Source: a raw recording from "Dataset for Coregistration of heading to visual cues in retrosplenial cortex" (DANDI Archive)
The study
Awake head-fixed mice stand in an air-floated circular chamber with visual cues on its wall. A motor turns the chamber and the mouse walks with the floor, so its heading relative to the cues changes while its head stays still. The authors ask how retrosplenial cortex relates the sense of heading to visual landmarks.

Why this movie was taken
It is one of many recordings, not picked for what it shows, from a session in which the wall cues were swapped between recordings; whether the lights were on is not recorded. Female mouse SKKS091 (TITL-GCaMP6s, Slc17a7-Cre) expresses the calcium indicator GCaMP6s in excitatory neurons, brighter when a neuron fires. One greyscale two-photon panel (920 nm) shows cell bodies and neuropil, 2.18 µm per pixel, about 830 µm across. The excerpt has 180 frames over 53.7 s, about 0.3 s apart, each averaging 3 raw frames, with 2x2 binning, light smoothing and fixed contrast; no motion or bleaching correction. Brief events are blurred. Chamber still 0.0 to 3.8 s, turning 3.9 to 53.7 s at about 20 degrees/s, back at its starting heading (about -80 degrees) at 22.8 and 40.4 s. Orientation may be rotated or mirrored.

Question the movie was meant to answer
Does the activity of individual neurons relate to chamber movement or to heading relative to the wall cues, and if so, how?

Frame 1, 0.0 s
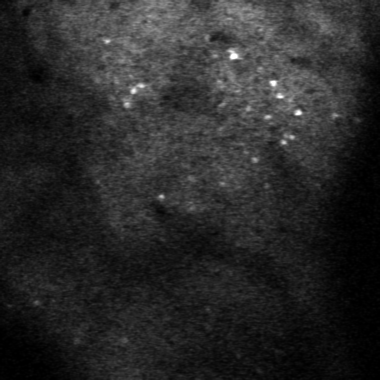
The tissue is a horizontal slice through the cortex of an awake mouse, presumably retrosplenial cortex given the study. Its excitatory neurons carry GCaMP6s, and spikes let calcium into the cell body, so a soma brightens within a few hundred milliseconds and, as known for this indicator, fades over a second or more. Between the somata lies neuropil, the mesh of dendrites and axons whose summed signal gives the diffuse haze. Retrosplenial cortex receives visual input and heading signals from the thalamus and its partners, and other work finds neurons there tuned to head direction and landmarks.

At this moment the chamber is still, at about -80 degrees, and only a sparse minority of neurons stand out: roughly fifteen to twenty compact somata, most in one patch of brighter neuropil, with a few scattered elsewhere. Most others rest near background. The dark patches and bands are probably blood vessels or their shadows, and the dim margins probably reflect uneven depth or illumination. A single frame cannot tell recent firing from high resting indicator.

Rotation will test this: a movement-driven cell should change when turning starts, whereas a heading-tuned cell should brighten again at the same heading on later passes.

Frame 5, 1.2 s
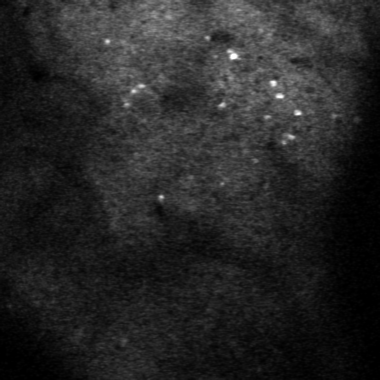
One excitatory neuron, at the edge of the brighter neuropil patch beside the broad dark area, probably fires a short burst while the chamber is still. Its soma is barely above the neuropil until 0.6 s, then stands out at 0.9 s and stays bright at 1.2 s. That fast rise and hold fits spikes opening calcium channels and GCaMP6s unbinding calcium slowly. Because the heading is fixed, neither rotation nor a change of heading triggered it; an internal drive, such as a small movement or arousal, is one guess.

The brightest somata hardly change, so they are either firing steadily or have high resting fluorescence. Several fainter ones dim, including a neighbour of the newly active cell and a soma far from the patch. Some may be decaying after earlier spikes, but a slight shift in focus could also do this, as well as explain a small soma appearing beside a dark vessel-like gap at 1.2 s. The neuropil shows no clear population-wide surge.

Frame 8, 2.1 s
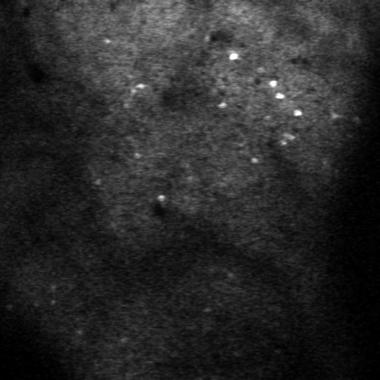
Individual excitatory neurons keep switching in and out of activity while the heading is fixed, so this turnover is the baseline against which rotation must be judged. The clearest riser is a soma below the bright patch. It is faint at 1.2 and 1.5 s, clearer at 1.8 s and distinct at 2.1 s, and that stepwise climb over about 0.6 s suggests several spikes adding calcium rather than one brief burst.

Meanwhile the small cell touching the brightest soma fades steadily until it is lost by 2.1 s, as expected when firing stops and calcium is pumped out. The neuron that came on earlier beside the dark area dips, then is bright again at 2.1 s, so it has probably not fallen silent.

Several other faint somata, scattered far apart, appear together only at 2.1 s. A slight focus shift could explain these, so they need to persist before counting as firing. The brightest somata stay bright, and the neuropil shows no sustained surge.

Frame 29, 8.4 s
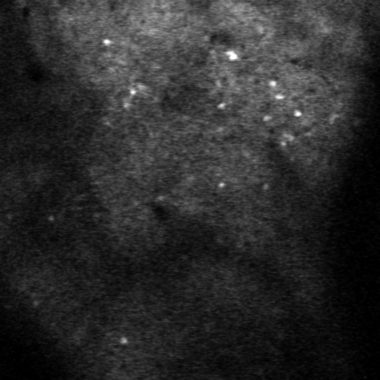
A small group of excitatory neurons brightens just after turning begins at 3.9 s, while most of the population does not, so any response to movement is sparse. Within 0.9 s, two somata on the patch's far side, the neuron beside the broad dark area and one near the dark band all rise, and a soma at the patch's upper edge, not clearly active before, comes on by 4.8 s and stays bright for several seconds. In other work many retrosplenial neurons follow passive rotation even in the dark (PMC8823706), so a vestibular or optic-flow drive is possible. With one start, and two of these cells dimming just beforehand, coincidence is not excluded. The neuropil shows no lasting surge.

Over the next seconds the active set is replaced cell by cell. The soma beside the small vessel-like hole fades from about 4.5 s, and one below the patch is lost by 8.4 s, slow declines that fit calcium clearance. An isolated soma far from the patch comes on at 6.6 to 6.9 s. Around 8.1 to 8.4 s one below the patch, a distant one and the cell touching the brightest soma follow.

The late onsets could reflect heading tuning. If so, the 8.4 s risers should return when the same heading comes round, near 27 and 45 s.

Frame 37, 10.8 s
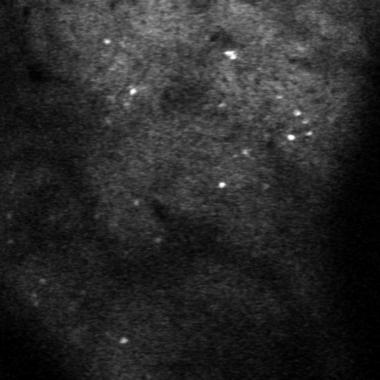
Continued turning, with the chamber sweeping through roughly another 45 to 50 degrees, goes with a handover of activity between neighbouring excitatory neurons. On one side of the bright patch, two close somata that were bright at 8.4 s decline in steps. One is nearly lost by 10.5 s, while the other is still faintly visible at 10.8 s, as expected if firing wanes and calcium clears. About 100 µm away, beside the dark band, one cell of a dim cluster climbs from 8.7 s to become one of the brightest by 10.5 s as its immediate neighbour fades. Two more somata close by appear from 8.7 s and persist. A soma between the fading and rising cells stays bright, so a focus shift is an unlikely explanation.

Below the patch, the 8.4 s riser strengthens by 9.3 s and holds, suggesting continued firing, and another soma emerges near 9.6 s. The neuropil shows no surge.

Successive heading-tuned cells could produce this sequence, but so could spontaneous turnover; the new risers should recur near 27.5 to 29.5 and 45 to 47 s if heading drives them.

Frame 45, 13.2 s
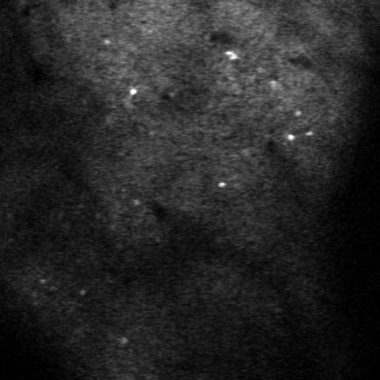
Over this interval, about another 48 degrees of turning, more excitatory neurons are falling silent than starting to fire. On one flank of the brighter patch, a soma that was clear at 10.8 s dims in steps and is almost lost by 13.2 s, and one of a close group nearby also disappears. Two far-apart neurons, one at the patch's opposite side and one isolated well below it, weaken over one to two seconds, as expected if spiking wanes and calcium is cleared.

Only a few neurons gain signal. A distant soma, barely there at 10.8 s, holds from about 11.1 s, and a faint one in the bright neuropil shows from about 12 s, though it fluctuates. The brightest somata persist, so the dimming is not general, but some dark gaps sharpen by 13.2 s, so a small focus shift may account for part of the loss of faint cells.

Sustained turning therefore does not hold these fading cells active. Heading tuning and spontaneous turnover both remain possible; the distant riser should return near 30 and 47.5 s if heading drives it.

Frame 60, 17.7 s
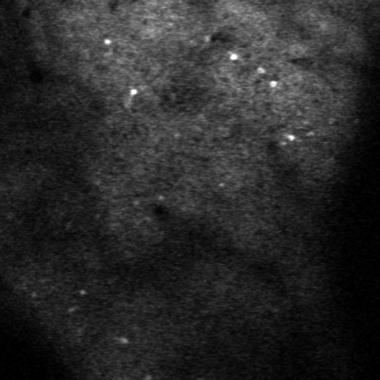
The active set of excitatory neurons turns over again as the chamber sweeps only about another 65 degrees, because the heading record slows from about 20 to 11 to 17 degrees/s between 14 and 18 s. An isolated soma at the patch's far side, faint at 13.2 s, is bright by 13.8 s and stays so to 17.7 s, suggesting continued firing. Meanwhile the bright soma below the patch fades over about two seconds and is lost by 16.2 s, as expected when spiking stops and calcium clears; another, in the patch, is gone by about 15.6 s.

During the slower turning the neuropil haze sinks by several per cent to its lowest near 16 s, and the brightest soma dims. From about 16.2 to 17.7 s several neurons then gain calcium together: the brightest soma recovers while the small cell touching it has faded, one of the bright row and one by the dark band return, the soma against the vessel-like hole returns, and the row's middle soma climbs from 17.4 s. A change in rotation speed could drive this dip and recovery, but so could arousal or a small focus shift, and one slowing cannot decide.

If heading drives them, the isolated neuron should rise again near 32.5 and 50.5 s, and the late row pair near 35 and 53 s.

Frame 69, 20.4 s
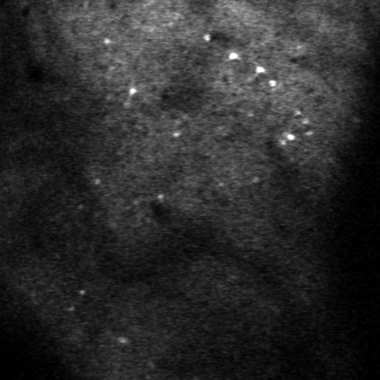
During another 54 degrees or so of turning, now back near 20 degrees/s, more excitatory neurons gain calcium than lose it, mostly within or bordering the bright patch. The middle of three bright somata in a row keeps climbing from 17.7 s, levels off by 18.9 s and stays strong, with thin processes, probably dendrites, visible by 20.4 s. An isolated soma below the patch's dark centre strengthens steadily over the whole interval, and a soma beside a vessel-like gap rises from about 18.9 s and is bright by 19.8 s. Near the dark band, a new soma appears between close neighbours at 19.8 s; others nearby show clearly only at 20.4 s and must persist.

Meanwhile, a bright soma across the patch dims by 20.4 s, so gain and loss coexist and a general brightening is unlikely. The patch's bright cells from 17.7 s persist, supporting real firing there. The neuropil shows no clear surge.

The clustering may reflect shared input as the starting heading nears, or activity that simply picked up as turning regained speed. If heading drives these risers, they should return near 35 to 37 s.

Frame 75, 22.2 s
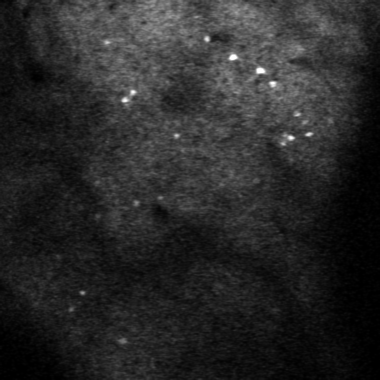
An excitatory neuron on the far side of the bright patch has abruptly started firing. Its soma, about 25 µm from a bright neighbour, is only a faint spot at 20.4 s, stands out at 20.7 s, is bright by 21.0 s and holds, so a rapid burst followed by continued spiking is likely. The neighbour keeps its signal until about 21.6 s and has lost only about a quarter of it by 22.2 s, so this is not a direct exchange between the two. A smaller exchange occurs beside the vessel-like hole, where one soma fades over about a second as another appears from 20.7 to 21.0 s and persists. Opposite changes this close together are hard to explain by focus alone.

Near the dark band, one of the somata that needed to persist jumps at 20.7 s and holds, supporting real activity. Several faint cells at the patch's lower edge fade, while the row of bright somata stays active and the neuropil shows no surge.

Turning was steady throughout, so movement alone does not explain these onsets. If heading drives them, the new risers should return near 38 to 39 s.

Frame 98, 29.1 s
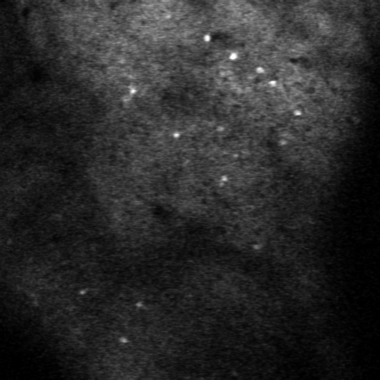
Neurons near the starting heading give way to a different set over about another 140 degrees of turning, and far more lose calcium than gain it. The two neighbouring somata on the patch's far side fade together and are nearly gone by 25.8 s, a decline that fits waning spiking and calcium clearance; one recovers in steps from 27.9 s and is bright at 29.1 s. The dark-band cluster also dims in steps, while a soma about 50 µm away strengthens from 25.8 s and peaks near 27 s, arguing against a general focus change. Below the patch, a neuron absent at 22.2 s appears by 22.8 s, peaks near 27 s and remains visible. Farther down, another is visible from about 24.6 s and weakens late.

The neuron below the patch is not the 8.4 s riser: its soma sits about 14 µm away, and the earlier cell stays dim when its heading returns near 27 s, as does the cell touching the brightest soma. No dark-band cell becomes prominent near 29 s either, as predicted from 10.5 s. These failures weaken simple heading tuning for all three cells. One repeat cannot exclude unreliable tuning, and steady rotation alone explains none of the onsets.

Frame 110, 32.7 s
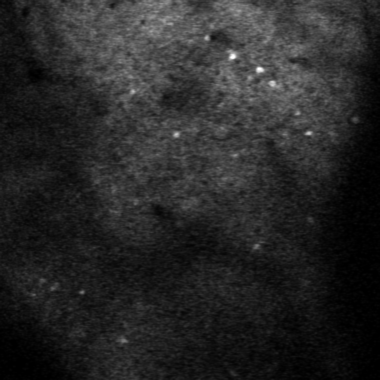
Through another 75 degrees or so of turning, more excitatory neurons lose calcium than gain it, but the exchange is local enough to look like real turnover. On one flank of the bright patch, a soma dims in steps until it is faint by 31.5 s, while another about 50 µm away emerges near 30.9 s and stays bright to 32.7 s. A close pair below the patch fades over about two seconds, and the soma beside the upper vessel-like gap declines to about half; both fit waning spiking and calcium clearance. Far from the patch, a small group of faint somata becomes clearer by 30.9 s and persists.

The isolated far-side neuron that came on at 13.8 s stays dark as its heading returns near 32.5 s, so it fails its first test of heading tuning. The flank riser is a different neuron, on the opposite side of the patch, which had come on at 8.7 s and again at 20.7 s, at other headings. One cell below the patch flares at 32.1 s above a lower level it has held through the interval; if heading drives it, it should peak again near 50 s. Two of the brightest somata hold, though sharper dark gaps mean a focus shift may explain some faint losses.

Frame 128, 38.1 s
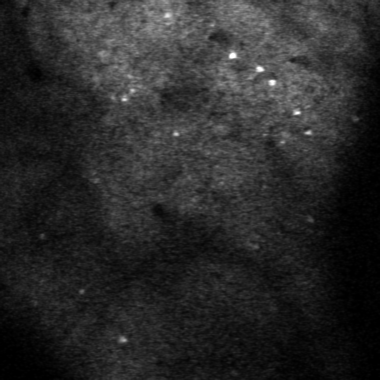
Heading-linked firing gets its best support so far from one excitatory neuron on the patch's far side. Its soma, dim until 37.8 s, jumps to a clear signal at 38.1 s beside a companion about 25 µm away that stays visible. It lies at the same place as the 20.7 s riser and switches on within a few degrees of the same heading, about -127 degrees, one turn later, as predicted. Coincidence remains possible on two passes, and the neuron was only weak at rest near -80 degrees, a heading at which it was bright while turning. If heading drives it, it should fade from about 41 s.

Other predictions fare worse. The soma beside the upper vessel-like gap fades from 33.6 s and is faint by about 36 s; it should have returned near 36 to 37 s. The neuron below the dark centre has been bright throughout and dims at 38.1 s. The middle cell of the row stays bright, with no distinct new rise.

Elsewhere, two somata on the patch's flank strengthen by 33.6 s and another at its upper edge emerges from about 35.4 s; all persist. A distant faint group fades, and neuropil shows no surge, so steady rotation is again accompanied by local turnover.

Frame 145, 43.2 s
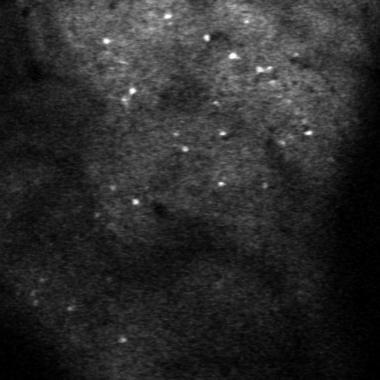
Around and just after the starting heading, excitatory neurons come on in two loose groups despite steady turning, with about three times as many gaining calcium as losing it. By 40.8 s one soma below the patch, the isolated far-side neuron and a dark-band cell brighten together. Between 42.0 and 43.2 s a second group follows: one soma below the dark centre, one against the row's middle soma, two elsewhere in the patch that had been inactive or only faint through earlier turns, and the neuron beside the upper vessel-like gap. Meanwhile one patch neuron fades from 39.0 s and the lowest of the row dims, so a focus change alone is unlikely. One turn earlier these headings brought no such burst, so shared input unrelated to heading, perhaps arousal, fits better.

The soma that comes on below the patch at 40.8 s is the 8.4 s riser, about 14 µm from the one seen at 22.8 s. Its onsets came near 10 and then -75 degrees, and it missed its heading at 27 s, which argues against heading tuning. The far-side neuron from 38.1 s has dimmed only slightly by 43.2 s, later than on the previous turn, so its onset repeats better than its duration. The neuropil shows no clear surge.

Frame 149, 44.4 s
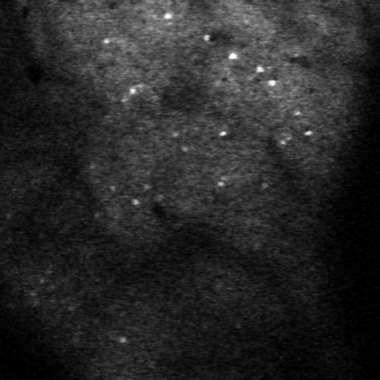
Local turnover continues through another 24 degrees or so of steady turning, with one excitatory neuron starting to fire as cells around it weaken. The lowest soma of the bright row, which dimmed from 40.8 s, is weak until 43.8 s, then climbs at 44.1 s and is bright by 44.4 s; a rapid burst letting in calcium would produce this. About 30 µm away, the small cell touching the row's middle soma fades in steps and is almost lost.

Below the patch, one soma drops sharply by 43.5 s and stays faint, another dims more gradually, and a third at the patch's lower edge disappears, which fits brief firing followed by calcium clearance. Dark gaps sharpen, so a small focus shift may add to these losses.

The dark-band cluster shows two distinct small somata at 44.4 s, but neither is prominent yet; its test comes at 45 to 47 s. Another soma nearby, clear only at 44.4 s, must persist.

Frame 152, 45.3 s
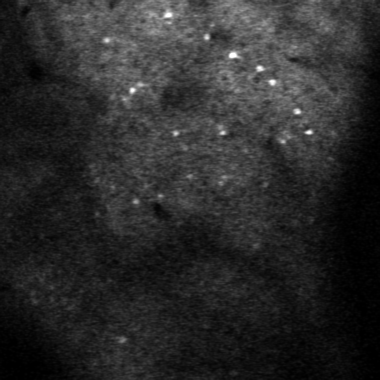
Excitatory neurons keep trading activity locally over about another 18 degrees of steady turning. The soma near the dark band that had to persist does: it climbs in steps from 44.4 s and is bright by 45.3 s, suggesting calcium building up from continued spiking. Below the patch's dark centre, one neuron strengthens from 45.0 s while another about 40 µm away fades. To one side of them, a bright soma dims by 44.7 s as a faint companion emerges against it from 45.0 s. These opposite changes argue for real firing differences, although a dark gap changes shape, so slight focus drift may affect the faint cells.

The riser near the dark band last peaked near 27 s, at almost the same heading, close to 0 degrees. That fits heading tuning on two passes, but on the first pass it was already bright at rest and began to fade at this heading. The cell touching the brightest soma again stays dark as its heading from 8.4 s returns, and the 8.4 s riser below the patch is fading, so neither supports tuning. The dark-band cluster weakens as its 45 to 47 s test begins, though the window is still open. The neuropil shows no surge.

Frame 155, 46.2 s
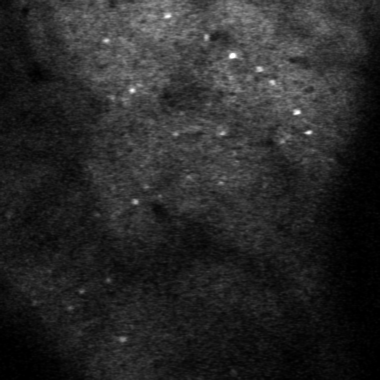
Excitatory neurons within the bright patch mostly quieten while a separate, distant group becomes active, over about another 18 degrees of steady turning. The lowest soma of the bright row, which came on at 44.1 to 44.4 s, dims in steps by 46.2 s, consistent with a burst followed by calcium clearance. Its middle neighbour and a soma below the patch's dark centre also fade, while the brightest of the row holds. Near the vessel-like hole, one neuron jumps at 45.6 s and then slowly dims, as the soma right against the hole fades.

Far from the patch, three faint somata within about 100 µm of each other emerge in stages from 45.6 s and are distinct by 46.2 s. Dark gaps sharpen near the patch, so a small focus shift may contribute to both gains and losses.

One of the distant trio is the 11.1 s riser. It comes on about 35 degrees earlier in heading than it did then, so any tuning is broad. The dark-band neuron that climbed at 8.7 to 10.5 s stays dim so far, with its window open until about 47 s.

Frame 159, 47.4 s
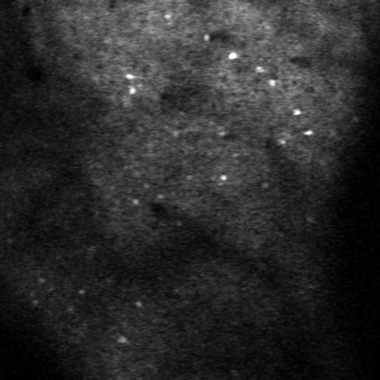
Two excitatory neurons begin firing within about another 24 degrees of steady turning while near neighbours weaken or hold. On the patch's far side, a soma emerges at 46.8 s and is bright by 47.4 s, beside a companion about 30 µm away that stays visible. Below the patch, another climbs from 46.5 s, suggesting calcium building over several spikes, as the faint cell almost touching it fades. This opposite change argues against focus drift alone.

The lowest soma of the bright row re-brightens from 46.8 s, so it fires in repeated bursts. Meanwhile an isolated soma above the far-side pair fades and is lost, and two of the distant trio weaken. The third, the 11.1 s riser, holds to 47.4 s, close to its predicted return. The dark-band neuron stays dim through 47 s, so simple heading tuning there has now failed on two turns.

The far-side onset repeats one seen at 29.1 s in the same soma, at nearly the same heading of about 50 degrees, though it is about twice as bright now. That is another two-pass hint of heading tuning. The neuron was silent at this heading near 10.5 s, so any tuning is unreliable or developed later. Steady rotation alone does not explain the onset.

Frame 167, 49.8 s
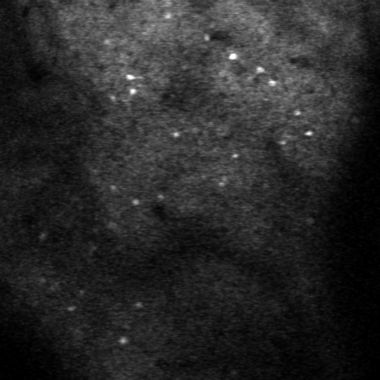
Excitatory neurons in and below the patch keep trading activity through another 48 degrees or so of steady turning. The neuron below the patch that climbed from 46.5 s falls by 48.3 s, while the faint cell almost touching it is visible again and remains so, as expected if the first stopped spiking and cleared its calcium. About 55 µm away, another soma becomes distinct at 48.3 s and holds. Below the dark centre, one soma strengthens until 48.9 s and stays bright, suggesting continued spiking, as one roughly 100 µm away is lost. Focus drift alone would not easily produce these opposite changes.

The soma distinct at 48.3 s is the one that flared at 32.1 s; it is brightest near 49 s, within about 25 degrees of that heading, a loose match to broad tuning. The far-side pair stays bright, so its late riser fires across at least 48 degrees of heading, arguing against a sharp preference. The isolated soma above that pair, the 13.8 s riser, is returning by 49.5 s; its test comes near 50.5 s, but it failed one turn earlier. Of the distant trio, the 11.1 s riser fades after 48 s while another brightens from 49.2 s, and the neuropil shows no surge.

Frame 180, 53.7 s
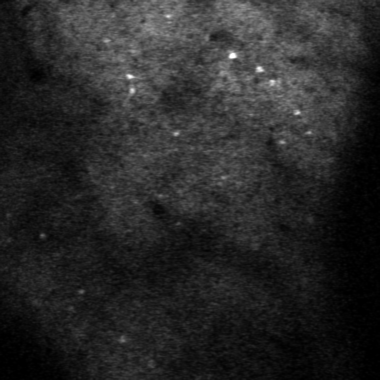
More excitatory neurons fall quiet than start firing as the chamber sweeps another 80 degrees or so at steady speed. Below the bright patch, one soma fades over about 1.2 s and is faint by 51.6 s, while another weakens unevenly and is gone by 52.5 s; both fit waning spiking and calcium clearance. The soma beside the vessel-like hole and two distant ones also fade. Nearby dark gaps sharpen, so focus drift may add to these losses, but exchange continues: one distant soma brightens by 51.6 s as its neighbour fades, and on the patch's flank one recovers by 52.5 s as another, about 50 µm away, weakens.

The far-side pair now separates. The late riser stays bright throughout, while its companion dims steadily to less than half by 52.5 s and is bright again by 53.1 s. Because the riser beside it holds, a pause and restart of firing is more likely than a focus shift. The isolated soma above them peaks at 50.7 s, close to the return predicted from 13.8 s, but it stayed dark there one turn earlier. No clear paired onset meets the 53 s prediction.

Across nearly three turns, local turnover outweighs any common response to movement. Heading tuning remains possible in individual cells, and two or three repeated onsets cannot establish it.

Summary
Excitatory neurons in retrosplenial cortex combine visual and heading signals, as known from other work. When they spike, calcium enters the soma and GCaMP6s brightens, then fades over a second or more. While the chamber was still (0.0 to 3.8 s), a sparse set was bright and individual cells already came and went. When turning began at 3.9 s, about five neurons rose within a second, without a lasting neuropil surge; after that the active set changed cell by cell. A dark-band neuron climbed by 10.5 s and stayed bright until about 23 s, across most headings, while others faded. The turn slowed between 14 and 18 s; the neuropil dipped near 16 s and several neurons rose together from 16.2 to 17.7 s. By 29.1 s a different set was bright. Loose bursts of onsets came at 40.5 to 43.2 s and near 47 s, and neurons below the patch and far from it kept switching on and off to the end. A few somata, including the brightest in the row, stayed visible almost throughout. Background texture stayed nearly constant, so focus drift was small and probably affected only faint changes.

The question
Partly for movement, and not clearly for heading. A few cells rose together at 4.2 to 4.8 s, slightly more than chance would give, but most did not, and turnover was already present at 0.9 to 2.1 s. Two recordings from other mice showed more onsets just after the start, so a stronger response could have been seen. With one start and one slowing, movement effects in single cells stay open. For heading, the best repeat is a far-side soma that switched on at 20.7 and 38.1 s, within about 3 degrees of the same heading, though its second response lasted longer and it was only weak at rest near there. Its neighbour came on at 29.1 and 46.8 s, near 50 degrees, but not on the first turn. Against this, the 8.4 s riser below the patch returned at 40.8 s at a quite different heading, and the dark-band neuron did not return. Across 77 active cells, onsets recurred one full turn apart no more often than at other separations, and 10 cells repeated better than scrambled traces where about four were expected. In freely moving mice about 12% of retrosplenial units are head-direction cells (PMC10932540), so few tuned cells would be unsurprising. Two to three passes, with unknown lighting, cannot establish tuning or separate cues from internal heading.

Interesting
1. Close neighbours sometimes change in opposite directions, as two somata about 14 µm apart did below the patch at 46.5 to 48.3 s. The exchanges are secure, but local competition is not supported: pairs within 60 µm were on average no more opposed than distant pairs. Independent inputs are enough. Test: the same comparison over longer recordings, then interneuron silencing.

2. A few somata stay bright at rest and across all headings (0.0, 13.2, 29.1, 45.3 and 53.7 s). They may fire tonically, or hold excess indicator or be unhealthy. Persistence is clear, the cause is not, and the brightest is clipped by the display, which hides changes. Test: targeted electrical recording, or a calcium-insensitive red marker with checks for nuclear filling.

3. Some neurons seem recruited late: one below the patch's dark centre and the middle soma of the bright row are faint at 0.0 and 13.2 s, climb from about 17 s as the slowed turn regains speed, and are bright at 29.1, 45.3 and 53.7 s, across different headings. Rotation speed, arousal or slow adaptation might do this, as might a small focus step. Confidence is moderate to low. Test: longer recordings with repeated stops, pupil and running measures and depth correction.

